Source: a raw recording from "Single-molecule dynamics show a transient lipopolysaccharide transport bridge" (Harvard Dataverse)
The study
The authors label one Lpt subunit (LptA, B, C, D or E) at a time with a dye and film single molecules in bacteria (inferred to be live Escherichia coli). By general knowledge, these proteins carry LPS from the inner to the outer membrane.

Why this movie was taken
It is one of several fields of cells carrying an arabinose-inducible LptC-LptA fusion, here induced according to the file name (concentration unknown); uninduced controls were also filmed. The 0.5 s interval matches recordings made for spot lifetimes. Grey: labelled LptB, the cytoplasmic ATPase of the inner-membrane complex (identity inferred from strain numbers; tag and dye unknown). Single panel, TIRF, lighting only the cell side next to the coverslip; cell outlines not shown. 150 frames, 0-74.8 s, the start of a 200 s recording; no stimulus during filming. Spot-rich 30.7 µm crop, 0.080 µm per pixel, smoothed, static background subtracted, fixed contrast, no bleach or drift correction. Brightness and spot counts cannot be compared between movies. Spots may also vanish by bleaching, blinking or leaving the lit zone; some may be dye on the glass.

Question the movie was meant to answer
How do labelled LptB spots behave over time, in position and persistence, when the LptC-LptA fusion is induced?

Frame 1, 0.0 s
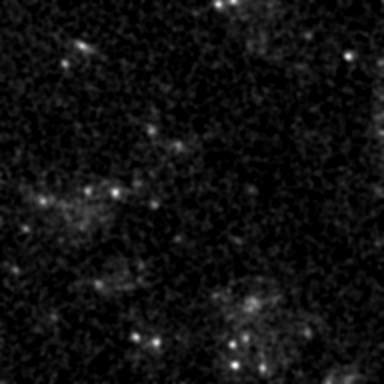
LptB is the cytoplasmic ATPase that powers LPS export. In other work, two LptB copies sit beneath LptF and LptG in the inner membrane, and their ATP hydrolysis pushes LPS out of the bilayer to LptC. From there LPS moves along periplasmic LptA to LptD-LptE in the outer membrane. Because LptB never leaves the cytoplasmic side, its motion reports what its complex is attached to. A free LptB2FG complex should drift through the fluid inner membrane, whereas one bridged to the outer membrane, where proteins hardly move, should stay put. Induced LptC-LptA fusion could take LptC's place in the complex and alter how bridges form, last or break; this movie asks whether LptB then holds still, and for how long.

At the start, roughly two dozen LptB spots stand out, many compact enough to be single complexes that stayed nearly still during the exposure. Some lie within or beside hazy patches, probably cell surfaces, where the haze may be fast-moving LptB, out-of-focus label or autofluorescence. One elongated spot could be a moving molecule or two close neighbours. Isolated spots may be dye on the glass. One frame cannot separate bridged from drifting complexes; persistence in place will be the test.

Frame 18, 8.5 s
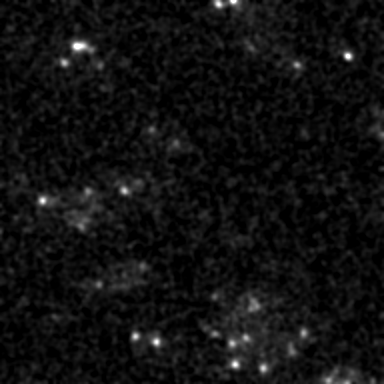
Over these 8.5 s a large share of the LptB spots behave as tethered complexes. The two pairs, the cluster beside the hazy patch and several others stay within about 0.1 µm of where they began. A complex free in the inner membrane would probably wander much farther, so this fits LptB2FG anchored through a bridge, although dye stuck to the glass would look the same, especially for the isolated spots.

Other spots turn over. Several disappear, some within 1.5 to 3 s, which could mean bridge release, bleaching or blinking. One appears by 3 s near the upper hazy patch and then holds its place, as expected if a drifting complex were captured, though a dye recovering from a dark state is equally possible. A bright spot in the left patch dims, is gone at 5.5 s and returns up to 0.7 µm from its start, so it may have moved or been replaced.

The elongated spot resolves into two maxima at 5.5 s, favouring close neighbours over one moving molecule.

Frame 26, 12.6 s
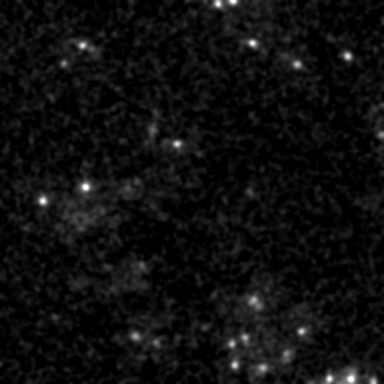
Most LptB complexes that held still earlier remain anchored: the pair at the upper edge and much of the cluster beside the large hazy patch barely move over these 4 s. Beside the left hazy patch, LptB flickers while staying close to one place. A molecule that was bright at 3.5-6 s and dim, though not dark, at 8.5 s is bright again by 9 s, shifts about 0.4 µm by 10 s, then stays put through 12.6 s. Because it never vanished, a fluctuating dye on a loosely held complex explains it better than fresh capture of a drifting one, though overlapping molecules are possible.

Its neighbour does the reverse: steady and bright through 11 s, it dims and sits perhaps 0.3 µm away at 12 s, then is almost dark at 12.6 s. It had already gone dark near 5 s and come back, so blinking is as likely as release or bleaching. One of the lower-left pair also dims sharply at 12.6 s without moving.

The elongated group now separates into at least two maxima, supporting close neighbours; by 12 s its outermost member is lost.

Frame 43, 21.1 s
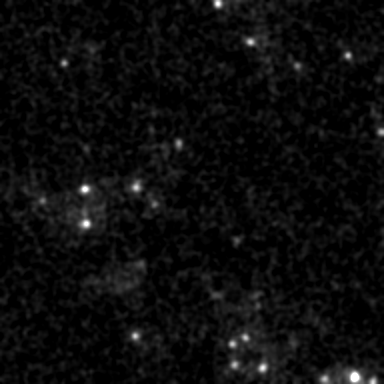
The population is separating into long-held LptB and LptB that comes and goes. Four spots in the cluster beside the large hazy patch stay in place for all 8.5 s, as would bridged LptB2FG.

In the left patch, the outer LptB holds within about 0.05 µm until 19.6 s, then loses roughly two-thirds of its signal in one step at the same site. Loss without movement points to dye bleaching or blinking. Since a complex carries two LptB copies, losing more than half hints that more than one complex may overlap there. Its neighbour wanders by up to roughly 0.3 µm and dims near 17 s before recovering. The LptB that went dark at 12.6 s is bright again by 13.6 s within about 0.2 µm, holds until 17.6 s, then sits some 0.4 µm farther on. Since 0 s it has advanced about 1.7 µm along the patch in short holds, as a repeatedly released and recaptured complex could, or a relay of neighbours. Another lights up abruptly by 21.1 s.

Elsewhere, one of the upper-edge pair and one of the lower-left pair vanish without moving, by 14.6 s and 13.1 s. Two spots fade and return within about 0.2 µm, favouring blinking or site reuse, so disappearance alone cannot measure bridge lifetime.

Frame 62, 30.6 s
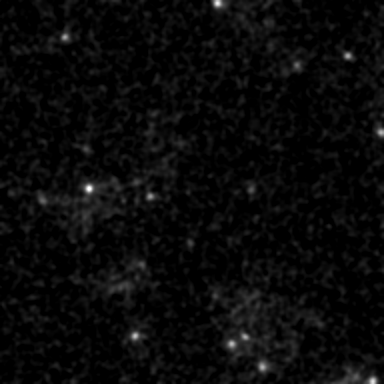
Long-held LptB keeps thinning out while short holds continue. In the cluster beside the large hazy patch, one of the four persistent LptB spots is lost by 22.6 s, but three stay within about 0.1 µm to 30.6 s, still as expected for bridged complexes.

The left patch shows a complete brief hold: an LptB appears by 22.6 s, stays within about 0.1 µm until 27.6 s and is gone by 29.1 s. Capture and release through a bridge would look like this, but so would a dye blinking on and then bleaching. The brightest LptB there dims at 29.1 s and vanishes by 30.6 s. Its upper neighbour fades, then recovers about 0.3 µm away, so it may have moved or been replaced.

Release is better supported just beside this patch, where an LptB nearly still until 27.6 s shifts roughly 0.6 µm over 3 s while remaining visible, although replacement by a nearby molecule is not excluded. Several isolated spots never move, so dye on glass remains possible for them.

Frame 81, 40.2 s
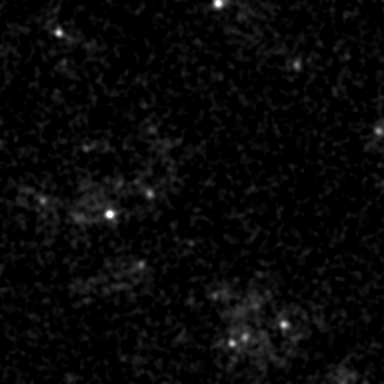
LptB keeps turning over in the left patch while a few complexes stay anchored. Its upper LptB stays within roughly 0.2 µm at full brightness, then dims at 38.7 s and is lost within a second. A second brightens over 32.1-33.2 s within about 0.3 µm of where the patch's brightest LptB was lost by 30.6 s, so it is probably the same complex with its dye back on, or a reused site. It is bright until 35.7 s, then fades almost in place to 39.7 s. Losing brightness without moving suggests bleaching or blinking more than bridge release, although overlapping molecules are possible. A third emerges by 38.7 s while the other two are still visible, so it is probably a different molecule; its hold is too short to judge.

Beside the large hazy patch, two LptB remain within about 0.1 µm, consistent with durable bridges, while the third is lost by 33.6 s.

Near the upper-left edge, an LptB that had wandered by about 0.3 µm shifts roughly 0.7 µm within about a second near 39 s, possibly release and recapture, or replacement. Two isolated, motionless spots vanish, as bleaching dyes would.

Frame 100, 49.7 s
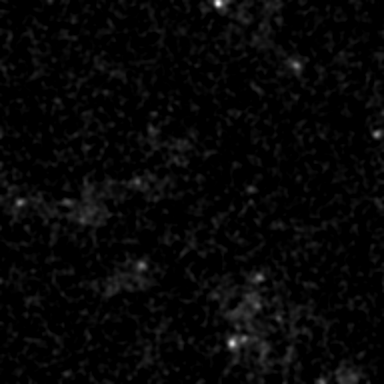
LptB now shows more clearly why disappearance is a poor readout of bridge release. In the left patch, the LptB that emerged by 38.7 s is missing at 43.2 s, then is bright again within about 0.1 µm at 44.7-45.2 s, as a blinking dye on a tethered complex would be. It later sits roughly 0.3 µm away and is gone by 49.2 s.

Toward that patch's outer end, LptB holds within about 0.1 µm until it vanishes after 48.2 s. About 2 µm beyond it, another LptB flickers faintly from the start of this interval and strengthens near 49.7 s while keeping its place. Such slow brightening does not look like one capture or one dye switching on; a complex or cell end moving deeper into the lit zone could do it.

Beside the large hazy patch, one complex stays fixed while its close neighbour falls to roughly half brightness with little displacement, as loss of one of two dyes would look. A third LptB shifts about 0.4 µm by 41.7 s, nearly fades, then settles some 0.6 µm from its start until 48.2 s: release and recapture, slow movement of a loose tether, or replacement. At the patch's upper side, another emerges by 48.2 s.

The upper-left LptB holds its new position for about 3.5 s and is lost by 43.7 s.

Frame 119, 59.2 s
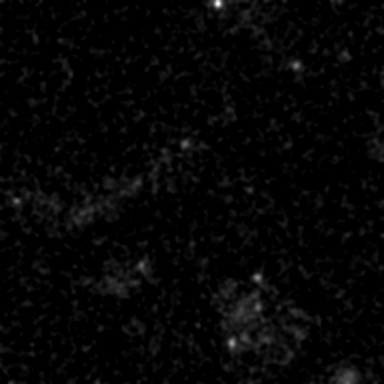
LptB again lights up, goes dark and returns at one place, which fits a fluctuating dye on a tethered complex better than a bridge breaking and reforming. At the inner end of the left patch, the site that lit up at 38.7 s and again near 45 s is dark at 49.2-51.2 s, bright by 52.7 s, nearly dark at 56.2 s, recovers within about 0.2 µm by 57 s and is gone at 59.2 s. Four bright episodes at one site since 38.7 s make a different molecule arriving by chance each time unlikely, although one fixed partner recapturing complexes cannot be excluded. A fainter LptB by the upper hazy patch also recurs at one site.

At the left patch's outer end, LptB shifts roughly 0.3 µm while brightening and then dimming, so a loose tether or overlapping molecules are possible.

Several complexes hold firm: the bright one beside the large hazy patch, one at that patch's upper side that appeared near 48 s, and one beside the lower-left patch mostly stay within about 0.15-0.2 µm, as durable bridges would. An LptB at the right edge vanishes by 54.2 s without visible movement beforehand, so bleaching or blinking is as likely as release.

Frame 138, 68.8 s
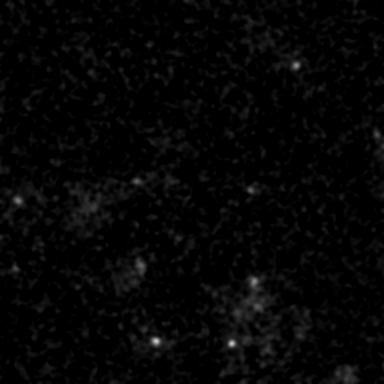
LptB keeps flickering at fixed sites, and one complex combines a small displacement, a nearly dark period and a return. At the upper side of the large hazy patch, the LptB held since about 48 s shifts about 0.4 µm by 62.2 s, is nearly dark from 64.3 to 67.3 s, then is bright again within about 0.1 µm of the shifted site at 68.8 s. A loosely tethered or briefly released complex with a blinking dye would do this, as could replacement. A fainter LptB left of that patch also recurs at one site.

At the inner end of the left patch, the recurring site lights up twice more, at 60.8-63.3 and 64.3-65.8 s, within about 0.2 µm. Six bright episodes since 38.7 s favour one tethered complex with a blinking dye over six separate captures. Beside it, another LptB shifts about 0.5 µm between 60.3 and 65.8 s while flickering, then is gone.

The brightest LptB beside the large patch remains fixed throughout, consistent with a durable bridge. The upper-edge LptB vanishes by 64.3 s without moving, so bleaching or blinking may explain its loss. A bright LptB appears by 67.8 s below the lower-left patch, within about 0.1 µm of the pair member lost near 13 s: a dye dark for 55 s, on a fixed complex or on glass, or recapture at one site.

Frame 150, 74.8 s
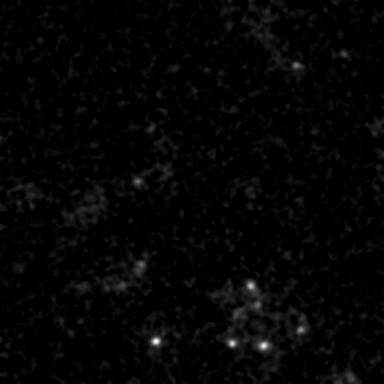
LptB ends the movie as a mix of firmly anchored and flickering complexes. The LptB that came back below the lower-left patch has now held within about 0.1 µm for 7 s, and the long-lived LptB beside the large hazy patch is still fixed, both as bridged LptB2FG would be, although dye on glass could match.

At the large patch's left side, a faint LptB that keeps recurring at one site flares at 69.8 s, dims, partly recovers at 73.3 s and is dark at 74.8 s, always within about 0.1 µm: a fluctuating dye on a tethered complex fits better than repeated capture. The upper-side LptB wanders by up to 0.4 µm while dimming and brightening, and now lies about 0.8 µm from where it held before 60 s, supporting slow movement of a loosely held complex, or overlapping molecules. Another emerges at the lower side by 72.3 s and brightens almost in place, possibly captured.

The left patch's outer LptB slips roughly 0.3 µm while dimming and vanishes by 73.8 s, so release is possible there, as are bleaching and loss from the lit zone. Stillness therefore suggests anchoring, but spot lifetime mixes bridge and dye behaviour, and this field alone cannot credit either to the fusion.

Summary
LptB is the cytoplasmic ATPase that powers LPS export. In other work, two LptB copies sit beneath LptF and LptG, and LptC and LptA link this complex to the outer membrane. A bridged complex should hold still, whereas a free one should drift; another envelope bridge, colicin to Tol-Pal, imposes outer-membrane immobility on inner-membrane proteins in this way (PMC5852019).

At 0.0 s about two dozen LptB spots stood out, and many barely moved by 8.5 s. Three stayed almost in place to 74.8 s: one beside the large hazy patch, one near the upper hazy patch and a fainter one beside the lower-left patch. An upper-edge one lasted to 63.8 s. Others appeared, held for a few seconds and vanished, as at 22.6-29.1 s in the left patch. A few shifted 0.4-0.7 µm while visible, possibly through release or replacement. About nine bright spots remained after 40 s. Haze faded as well, so bleaching probably explains much of that decline. Many losses were abrupt and in place, and several sites relit, as dyes would.

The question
This movie answers partly. LptB position is clear: most visible spots stay within about 0.1-0.3 µm for seconds, and a few for tens of seconds (compare 0.0, 12.6, 40.2, 59.2 and 74.8 s), as tethered complexes would. Fast-moving LptB may be blurred into haze, so the stationary fraction is unknown.

Persistence is mixed, from bursts of about 2 s to the full 74.8 s. Disappearances cannot be read as bridge release, because spots dim in place (19.6-21.1 s) or return (43.2-45.2 s), and some may be dye on glass. Two uninduced recordings from the dataset also show LptB held beyond 60 s, abrupt loss in place and returns to old sites. Their ranges overlap those of the three induced fields compared, so no effect of the LptC-LptA fusion can be assigned from these fields.

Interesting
1. LptB returns to old sites. One site at the inner end of the left patch lit up six times between 38.7 and 65.8 s within about 0.2 µm. The spot below the lower-left patch at 67.8 s lies within about 0.1 µm of one lost near 13 s. Such returns are far more frequent than chance overlap. One dye may blink on a tethered complex, or a fixed outer-membrane partner may recapture complexes; glass-bound dye would match too. Confidence: high for the returns, low for the cause. Test: label LptD in a second colour and measure dark times in fixed cells.

2. Some LptB creeps in holds and steps. One advanced about 1.7 µm along the left patch from 0 to 21 s, with brief dark gaps; another moved about 0.8 µm at the upper side of the large patch from 60 to 75 s. This could be repeated release and recapture, a loose bridge, or a relay of neighbouring molecules. Confidence: low to moderate. Test: track at faster frame rates with sparser labelling, and with LptA depleted.

3. LptB dims without moving (left patch, 19.6-21.1 and 35.7-39.7 s). The first step removed about two-thirds of the signal, more than one of two equal dyes, so complexes may overlap there. Confidence: high for the step, low for the cause. Test: count brightness steps and vary laser power, since only bleaching should speed up.

